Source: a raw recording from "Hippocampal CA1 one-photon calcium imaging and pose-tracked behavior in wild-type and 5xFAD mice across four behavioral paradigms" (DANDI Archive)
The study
The collection images dorsal hippocampal CA1 through a GRIN lens with a head-mounted one-photon miniscope while a camera tracks freely moving mice in open fields and a contextual fear task. It is meant for asking how CA1 cells represent place, movement, objects and context across days, genotypes and treatments.

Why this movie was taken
Wild-type female H14, 7 months old, explores a round 98 cm arena with black, white and striped floor sectors, a week after a first session on a striped floor. No drug is listed. GCaMP6s (AAV, CAG promoter) brightens as calcium rises in active neurons. Left: fluorescence at fixed contrast. Right: local dF/F above each pixel's 30th percentile, diffuse background removed, black 0 to white +73.2%; field-wide changes show only on the left. The clip starts 8 s into the session and lasts 59.43 s: 178 frames, each averaging 10 raw frames, about 0.34 s apart, so fast onsets are blurred. Pixels 2.53 µm; rigid motion correction; compression leaves blocky texture. Behaviour is not visible. Scored speed is mostly 10-24 cm/s, 6-9 cm/s in the last 6 s; rearing bouts fall between 17.4 and 53.0 s, the longest 47.3-50.9 s; the mouse alternates between wall and centre (longest centre stay 31.3-44.5 s). It was not selected for any event.

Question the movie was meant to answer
Where and when does CA1 calcium activity change during exploration, and does it relate to position, floor sector, speed or rearing?

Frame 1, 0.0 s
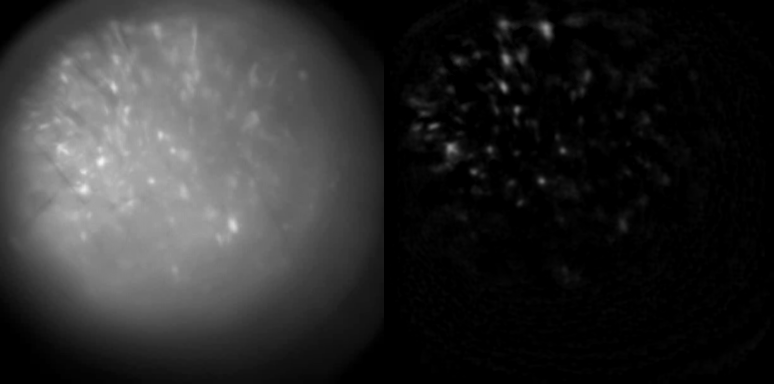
Dorsal CA1 is seen here through a GRIN lens, in a layer where densely packed pyramidal cells lie among inhibitory interneurons. The CAG promoter is not neuron-type specific, so a lit spot cannot be assigned to either class by GCaMP6s alone. In other recordings, CA1 pyramidal cells fire sparsely: each bursts in one or a few places, shaped by CA3 and entorhinal input and by local inhibition. Spike-driven calcium entry brightens GCaMP6s, which decays over a second or more, so each spot reports recent firing. The experiment asks whether such ensembles change as the mouse crosses floor sectors, moves between wall and centre, changes speed or rears.

The network is already active as the clip opens. Several dozen compact foci, probably somata, stand above their own low baselines, mostly in one half of the field, while many neighbours remain dark. That patchiness fits sparse coding, but uneven expression and focus could also produce it. One of the brightest cells in raw fluorescence, away from the main cluster, is only faint in dF/F, so its brightness is mostly baseline, from strong expression or sustained calcium. Elongated foci toward the edge may be dendrites or cells stretched by lens aberration. Thin dark lines are probably blood vessels. One frame cannot tell rising from decaying transients.

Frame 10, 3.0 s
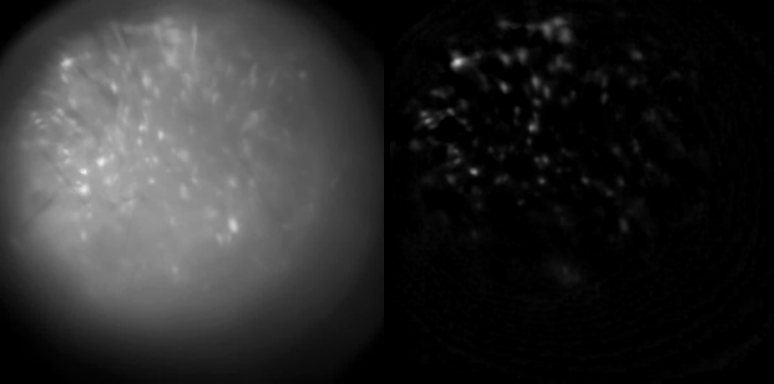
The active set of CA1 cells is turning over while overall activity stays similar: some cells start calcium transients as others decay. A cell near the edge of the dense cluster brightens by 0.7 s and stays high through 3.0 s, in raw fluorescence as well as dF/F, so it probably kept firing for some of that time, though slow GCaMP6s decay also prolongs the signal. A more central group rises from about 0.7 to 1.3 s, then fades slowly. Meanwhile the bright cell on the cluster's flank at the start falls almost to background by 3.0 s, and several small foci near the centre emerge only after 2 s.

These staggered onsets argue against one shared artefact or a synchronous network event. At the scored speeds, the mouse could cover some 30-70 cm in this time, enough to leave one place field and enter another. Place coding is therefore plausible, but without her path or repeat visits it remains a guess.

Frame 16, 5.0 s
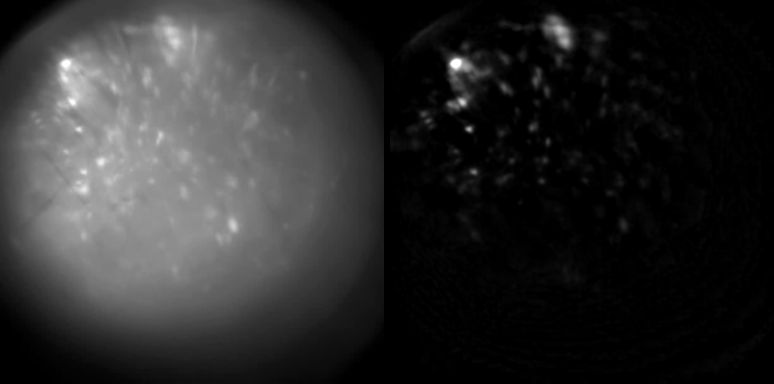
CA1 activity is now concentrating in two patches near the edge of the imaged field. The cell already active at 3.0 s gets brighter from 3.4 s and reaches the top of the dF/F range by about 4-5 s. Slow GCaMP6s decay cannot explain a further rise, so calcium is still entering, probably through continued firing. A smaller neighbour rises from about 3.7 s, and a pair of foci between them follows from 4.4 s. A broader patch, about 270 µm farther along the margin, grows over the same time, from about 3.4 s.

By 4.7-5.0 s a diffuse glow fills the space between the first cell and the newly active pair, in raw fluorescence too. It may come from dendrites and axons, out-of-focus somata or scattered light; astrocytes are possible because CAG is not neuron-specific. The stepwise recruitment of neighbours is more clustered than the scattered turnover before. Many central cells hold or fade slightly and raw fluorescence elsewhere rises by only about 2%, so this is mainly local. Both patches start just before the mouse enters the centre at 3.7 s and the white sector at 3.9 s; her approach could contribute, but one crossing cannot show it.

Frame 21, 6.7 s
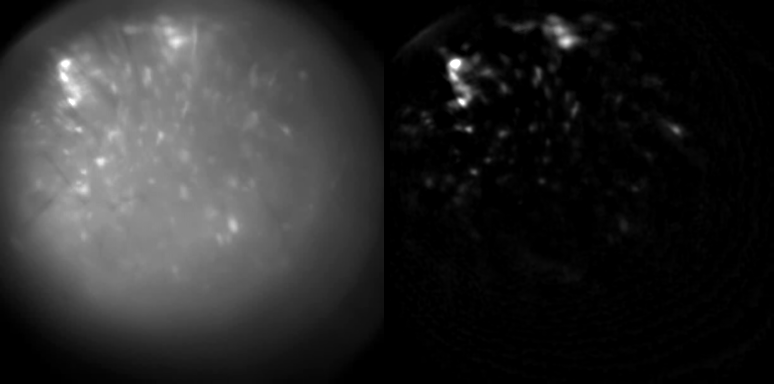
The CA1 activity in the two marginal patches reaches its height and begins to subside, while some cells within them are still joining. Both patches peak together at about 5.7 s, then lose some 15% by 6.7 s. The diffuse glow beside the first cell, which stays near the top of the dF/F range, sharpens into a curved chain reaching the pair of foci by 6.0-6.7 s, with a distinct focus just next to that cell still brightening. Closely packed somata or processes in the gap probably joined in, more than scattered light alone. The far pair lit before the gap filled, so this was not a simple front moving outward.

In the other patch, the peak shifts toward the field centre while activity extends along the margin, probably one group decaying as another rises. Joint peaks some 280 µm apart suggest a shared drive or coincidence rather than spread from one to the other. Slow local calcium microwaves, reported in hippocampus after viral GCaMP expression (PMC11265795), remain an alternative to clustered place-related firing. The mouse leaves the centre at 5.6 s, as both patches peak.

Elsewhere, ordinary turnover continues: an isolated cell on the opposite flank rises from about 5.7 s, an elongated central focus from 5.4 s, while several small central foci fade.

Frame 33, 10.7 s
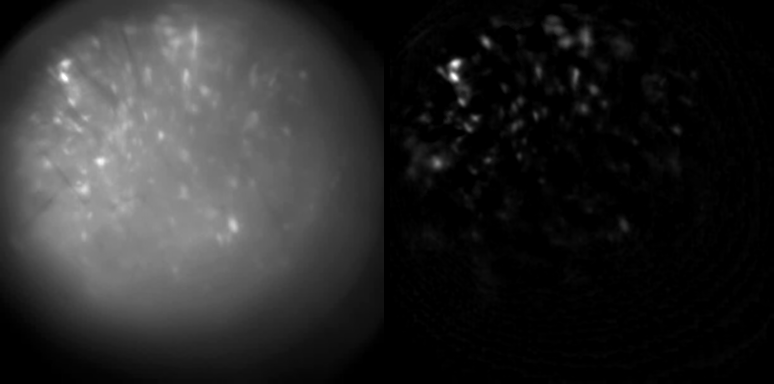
CA1 activity shifts from the two marginal patches to a more scattered set of cells. The pair at the far end of the curved chain, the glow bridging to it and the second patch all fade gradually, as expected when firing stops and GCaMP6s decays. From about 8.7 s several small groups in the dense cluster rise; an elongated focus follows by 9.4 s, and a diffuse patch on the flank grows through 10.7 s. Raw fluorescence rises by about 5% around that flank patch, probably from neuropil and out-of-focus cells, but not across the cluster as a whole.

The first marginal cell stays high, though past its peak, and its close neighbour now matches it, with a thin process-like streak beside them. Several seconds at 10 cm/s or more fits a single place field poorly, unless she circled back; persistent firing or abnormal calcium handling is possible.

New foci just beyond the fading pair could suit a slow local wave, but simultaneous distant recruitment and the lasting source argue against one travelling front. No scored rearing bout has begun, so rearing cannot explain this change.

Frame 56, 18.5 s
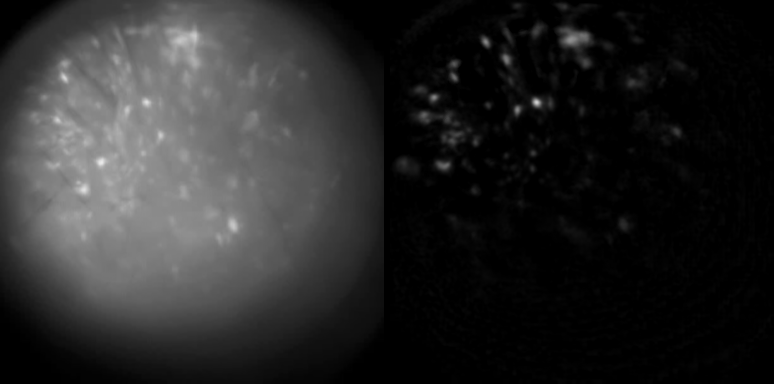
The CA1 ensemble turns over again, with the marginal pair giving way to other groups. The first cell and its neighbour keep dimming together and are still visible at 18.5 s. GCaMP6s alone should decay faster, so their firing or calcium entry probably tapered off. The broad patch farther along the margin reactivates from about 13.4 s, peaks near 14.8-15.8 s and fades in place, which again argues against a travelling wave. It does so while the mouse is by the wall, long before any rearing. The diffuse flank patch gives way to a sharper crescent by 13.4 s, perhaps two adjoining somata, which persists.

A quicker change comes between 17.1 and 18.5 s: a dark central site becomes one of the brightest cells, also in raw fluorescence, while a neighbour, a cell beside a vessel and a flank group rise. The first scored rearing bout starts at 17.4 s, as the central cell switches on, so a link is possible. She is also passing through a black sector (16.7-17.7 s) and leaving the centre at 17.9 s, so this single coincidence cannot separate rearing from position. Streaks along vessels from about 16 s suggest slight tissue or focus movement, which could explain weaker changes but less easily the bright central cell.

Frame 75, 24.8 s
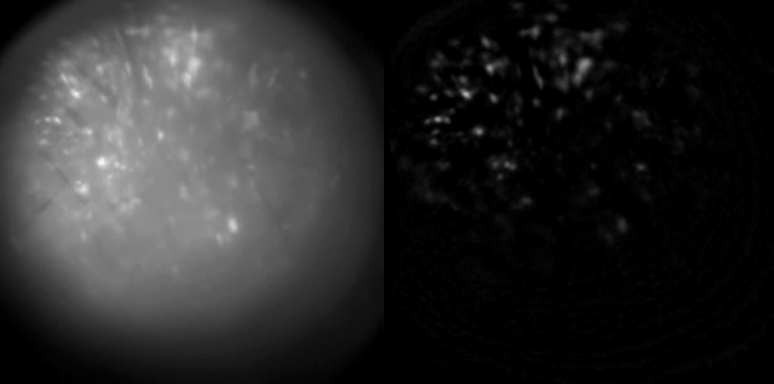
CA1 activity broadens to a peak near 20 s and is then handed over in steps among moderately active cells. Lit foci across the field outside the margin rise from about three before the first rearing bout (17.4-18.8 s) to ten or more by 19-20 s, spanning the second bout (19.2-19.8 s), and stay numerous until about 24 s. Recruitment thus follows rearing onset here but outlasts it, so rearing may contribute without being the only drive.

The bright central cell fades from 18.5 s and is faint by about 22-23 s. This fits GCaMP6s decay after a brief burst, unlike the lingering marginal pair. As it fades, a tight group of small foci on the flank sharpens by 19.5 s, and its brightest members change by 22.8 s. In the cluster, one focus is lit from 19.5 to 21.5 s, then gives way to an adjoining group by 23.8 s.

The broad marginal patch fades while a compact cell beside it brightens by 19.5-20.5 s. By 23.8-24.8 s the signal there is larger and elongated, probably because a neighbour joined. Successive short transients suit place-related sequences better than a single rearing response. Thin vessel-aligned streaks suggest slight tissue movement, so elongated foci there are less certain to be neuronal.

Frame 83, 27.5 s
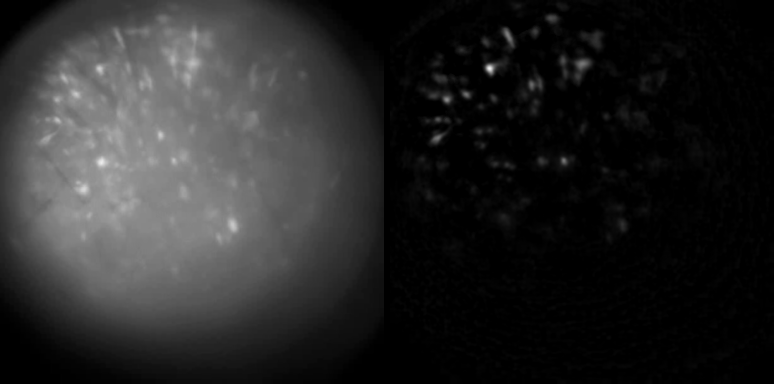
CA1 activity passes to another set of cells through staggered onsets, while much of the earlier ensemble decays. In the dense cluster, an already faintly active cell climbs from about 25.2 s, is among the brightest by 25.9-26.2 s and remains high at 27.5 s, so probably it fired repeatedly. A central cell appears around 25.9 s, peaks near 26.5 s and begins to dim, as after a short burst; an adjacent focus rises by 27.2-27.5 s. Two closely spaced foci and a teardrop-shaped flank cell then emerge at 27.2 s. The flank cell also brightens in raw fluorescence, and its taper may be a proximal dendrite. Meanwhile the elongated marginal signal weakens and a compact flank focus fades.

These onsets are distant and spread over about 2 s, which favours separate cellular drives over a travelling wave. Place-related firing is plausible because the mouse could cover 25-65 cm, but her path is needed to test it. A bright streak growing beside a vessel from 25.9 s is less certain, since slight tissue movement could contribute.

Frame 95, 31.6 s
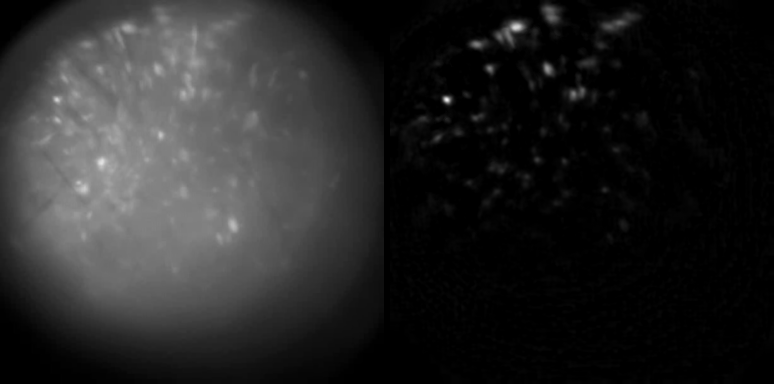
CA1 activity shifts toward the field edge while two separate cells fire strongly farther in, as the 27.5 s ensemble decays. The leading cluster cell, the teardrop-shaped cell and the central pair all fade. A compact flank cell, moderately active before, jumps between 28.9 and 29.9 s, peaks near the top of the dF/F range and is still bright at 31.6 s, so it probably keeps firing for a time. Another cell emerges from a dim site by 29.5 s, peaks near 30.2-30.9 s, then begins to dim.

Along the margin, one focus rises by 28.9 s, adjoining cells by about 30.2 s, and a broader patch farther along by 30.9-31.6 s, also in raw fluorescence. This order resembles spread, but over some 350 µm in 2-3 s it is far faster than reported microwaves (5-25 µm/s, PMC11265795). Separate onsets or edge focus shift remain possible.

The mouse has been in the centre since 26.2 s and leaves it only from 30.4 to 31.3 s, so the rises at 28.9-30.2 s begin inside the centre and were not started by entering it. The first coincide with a brief white-sector crossing (28.7-29.3 s), a weak hint at most.

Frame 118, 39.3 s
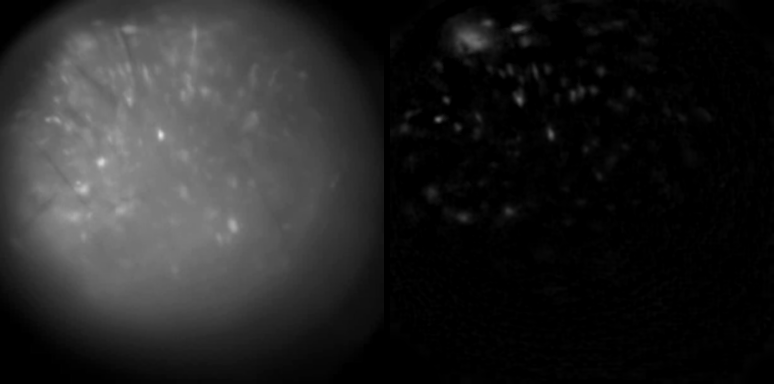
CA1 activity keeps turning over while the mouse stays in the centre, so no fixed "centre" ensemble is held. During this time she crosses from a white through a black and a striped sector into another black one, so position within the centre changes too. The bright flank cell of 31.6 s fades over several seconds. Two neighbours rise by 32.9 s; one then dims while the other strengthens, peaking near 36.6 s, so they probably have separate drives. Their rise overlaps a short rearing bout (32.2-32.8 s), but a second bout (34.3-35.1 s) brings no comparable jump. Curved, process-like signals beside them peak around 35.6-36.6 s. A row of adjoining cells in the cluster is brightest over the same period, then weakens. Most of the earlier marginal activity declines by 37.9-39.3 s as a central cell lights up, also in raw fluorescence.

Other signals are slower and softer. Two diffuse spots on the flank emerge by 34.2-35.6 s and persist, joined by a third nearby at 39.3 s. A much broader marginal glow appears between 37.6 and 38.6 s and then holds, also in raw fluorescence. It looks too wide for one soma, so it may be neuropil, several out-of-focus cells or an astrocyte; a local calcium wave is possible, but no moving front is visible yet.

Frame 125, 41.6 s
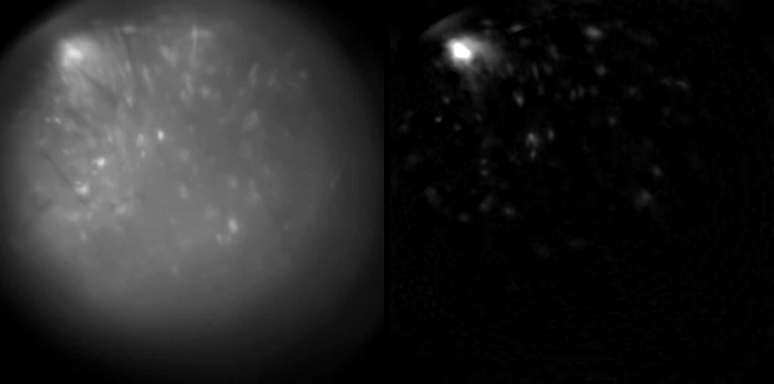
CA1 calcium now rises sharply in one place: the broad marginal glow turns into an intense local event while most cluster cells, including the row of adjoining cells, weaken. The glow changes little until about 40.0 s, then a compact core forms at its side by 40.3-41.0 s and reaches the top of the dF/F range by 41.3-41.6 s, with a clear rise in raw fluorescence too. Strong new calcium entry or release is therefore likely. The core is several times wider than nearby somata, suggesting several cells recruited together, though one very bright out-of-focus cell or an astrocyte is possible. A faint inward tail may be processes, but the lens edge brightens too, so part of the halo is probably scattered light.

The event is also moving. From 40.0 to 41.6 s its peak and half-rise edge shift about 40 µm along the margin and inward, some 25 µm/s, the upper end reported for hippocampal microwaves (5-25 µm/s, PMC11265795). Separately, two adjoining central foci emerge at 41.3-41.6 s, beside the fading central cell. All this occurs mid-centre stay, so crossing its boundary is not the trigger; the core forms as she re-enters a black sector at 40.3 s, and a rearing bout starts only at 41.6 s.

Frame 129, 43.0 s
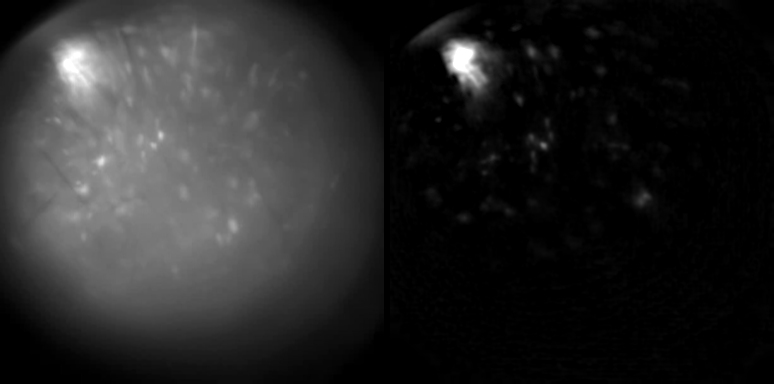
The local calcium event in CA1 now spreads inward as well as intensifying. The core stays at the top of the dF/F range, and from 42.3 s separate bright strands grow from its inner side. The half-rise edge advances roughly 50 µm between 41.6 and 43.0 s. The strands are also clear in raw fluorescence, which has more than doubled at the core, so real calcium entry or release is reaching new structures. Their parallel course suggests dendrites or axon bundles, perhaps with cells stretched by the lens. The brightening lens edge and soft outer halo are probably scattered light.

The leading edge moves at about 35 µm/s, faster than reported microwaves (5-25 µm/s, PMC11265795), though halo around a brightening source exaggerates it; the centre of the activity moves at about 18 µm/s, within that range. Either speed would also suit an early spreading depolarization (1-10 mm/min, PMC10623724). Whether it travels on or stalls should help separate them. A rearing bout (41.6-42.8 s) overlaps this spread, but the event was already intense when it began.

Elsewhere ordinary activity continues: a compact central focus switches on at 42.6 s beside the earlier pair, and two foci nearer the margin rise by 43.0 s. Neither is evidence of field-wide recruitment.

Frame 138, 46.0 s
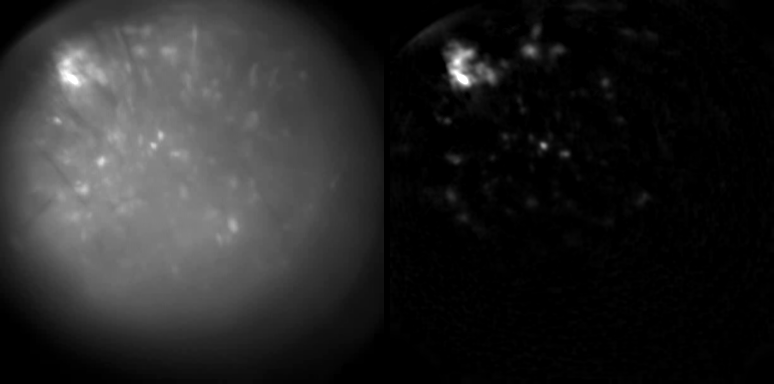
The local CA1 calcium event stops widening and starts to break up, while the activity inside it keeps shifting inward. The whole site peaks at about 43.5 s. An inward arm lengthens by a few tens of µm along the margin between 43.0 and about 44.3 s, with little further advance, while the original core and its halo dim. What looked like one mass resolves into packed foci, and one on the inner flank becomes the brightest by 45.7-46.0 s. With the outer part fading first, the centre of activity moves about 20 µm inward in 3 s (about 7 µm/s). Several cells or processes, recruited and recovering in sequence, now fit better than one out-of-focus soma. The slow, limited advance suits a microwave; stalling of the outer limit without wider recruitment weakens the spreading-depolarization idea. The fading lens edge supports scattered light. The decline begins before the rearing bout at 44.1-45.2 s and before she leaves the centre at 44.5 s, so neither ended the event.

Elsewhere, the central focus stays active and an adjoining cell joins at 45.7-46.0 s. A cluster group rises by 44.3 s, then weakens. Two already faint foci beyond a dark gap from the arm strengthen, so spread to them is uncertain.

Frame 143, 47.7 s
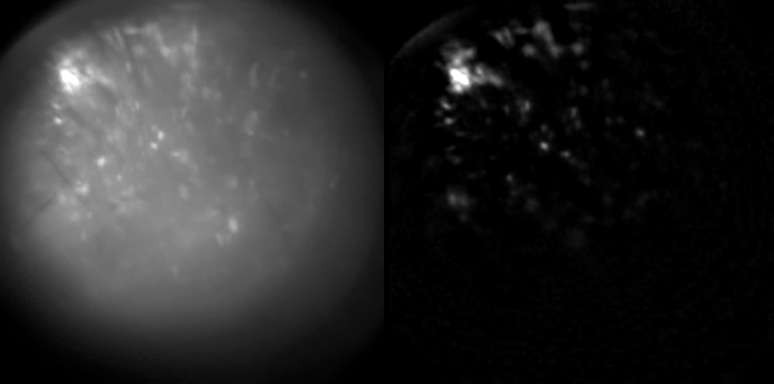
CA1 activity broadens again: many scattered cells begin calcium transients while the local marginal event persists. Within that event, the inner-flank focus grows and stays at the top of the dF/F range. Its inward arm advances little, but the centre of activity still creeps inward at roughly 10 µm/s as the outer part fades, so calcium entry or release probably continues in recruited cells and reaches a few new ones.

Elsewhere onsets are staggered. A cluster cell rises at 46.3 s, is brightest at 46.7-47.0 s and dims. Two stacked foci follow at 46.7-47.0 s, another small group builds through 47.7 s, and an isolated cell on the opposite flank brightens by 47.3 s. The earlier central pair weakens slightly. Distant, separate onsets suggest ordinary ensemble recruitment rather than outward spread of the event. Along the margin, strands and a patch beyond the dark gap also strengthen, so a link there remains possible.

Most rises begin before the long rearing bout at 47.3 s and after the short one ended at 45.2 s, so rearing itself did not start them, though preparation might. Radial streaks near vessels suggest slight tissue or focus movement, making the marginal gains less certain.

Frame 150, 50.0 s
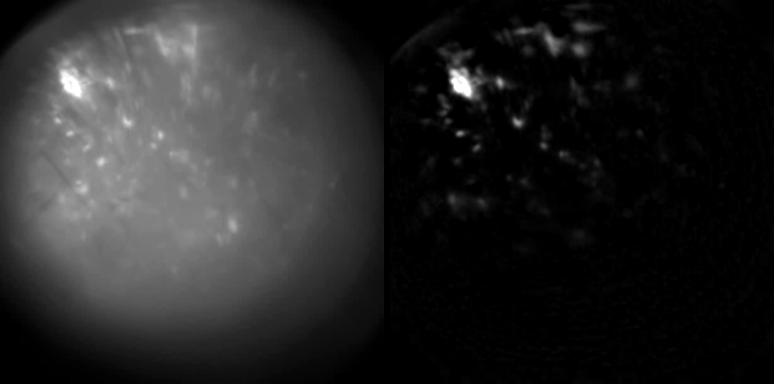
The local CA1 calcium event is contracting onto its inner end while that end still moves inward. Its inner-flank core widens and stays at the top of the dF/F range through 50.0 s, while the older outer part weakens, and the centre of activity shifts about 25 µm in just over 2 s (roughly 10 µm/s). The inward arm fades except for one compact focus near its tip, which sharpens from 48.3 s and persists. The arm was therefore probably several cells or processes recovering at different rates. Slow inward migration without widening fits a confined microwave-like event.

Farther along the margin, the second patch rises to a modest peak at about 49.0 s, also in raw fluorescence, then starts to fade.

Nearby, a faint group of cluster cells gains a crescent-shaped signal from 48.0 s, strongest about 49.0-49.7 s and clear in raw fluorescence, perhaps adjoining somata or a soma with a process. A focus below the core rises from 48.0 s, and its neighbour follows by 49.7 s. Meanwhile the central focus weakens and the isolated opposite-flank cell fades.

These gains fall within the long rearing bout, and raw fluorescence across the field briefly rises about 6% near 47.9 s, so rearing-related recruitment is possible. Simultaneous losses and staggered timing argue against a uniform rearing response.

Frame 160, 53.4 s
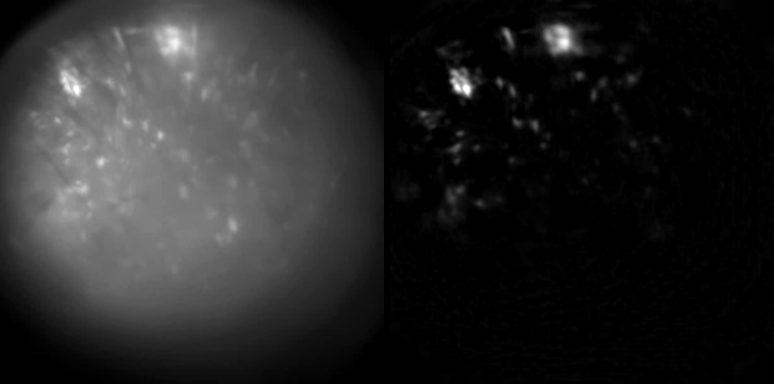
A second local CA1 calcium event is starting along the margin while the first recovers. The first event's core breaks into several foci that shrink and dim from about 51 s, though the brightest stay near the top of the dF/F range; its inward drift slows to a near halt. This supports several packed cells or processes recovering separately.

Roughly 270 µm farther along the margin, the patch that peaked at 49 s has been fading until about 52.0 s, then reverses, rising from 52.7 s and jumping by 53.4 s, also in raw fluorescence. It is too wide for one soma and has a mottled core, so probably several neighbours joined. A narrow streak between the sites brightens only with this jump, and no front crosses the gap, so separate ignition fits better than spread. Recurring microwaves are plausible, but strong local recruitment remains possible.

Elsewhere, the crescent fades as an adjoining cell rises from 52.4 s, and a flank group gains from 51.7 s. The long rearing bout ended at 50.9 s, but a shorter one runs from 51.4 to 53.0 s. The event's first rise falls late in that bout and its jump spans the end, so a link cannot be excluded; a mere response to rearing onset is unlikely with a lag above 1 s.

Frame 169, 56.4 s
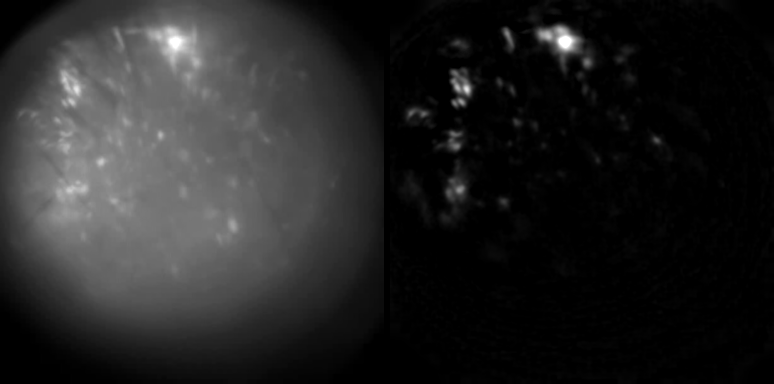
CA1 calcium is now dominated by the second marginal event, which reaches its height, then narrows while reaching neighbouring structures. Its core climbs to the top of the dF/F range by 53.7-54.4 s; raw fluorescence there roughly doubles and holds on a plateau to about 56 s, while the site as a whole peaks near 54.4 s and then shrinks. By 56.4 s it has gained an extension along the margin toward the first event and an inward streak beside a separate focus, also in raw fluorescence. Several cells or processes were therefore probably recruited in sequence; plateau-like activity is also reported for microwaves (PMC11265795).

The first event keeps fading slowly, yet a pair of foci nearly 40 µm beyond its inner core rises by 54.1-55.1 s. This is the next structure in the direction the event had been moving, so limited spread is plausible. Beyond them a curved marginal group and a cluster group sharpen, and a deeper flank group gains by 56.4 s. These were already rising by 53-54 s, together and over more than 200 µm, which fits separate drives better.

Most scattered central foci dim, while an opposite-flank cell rises by 56.4 s. The mouse is now slower and no longer rearing, so reduced movement-related drive may contribute.

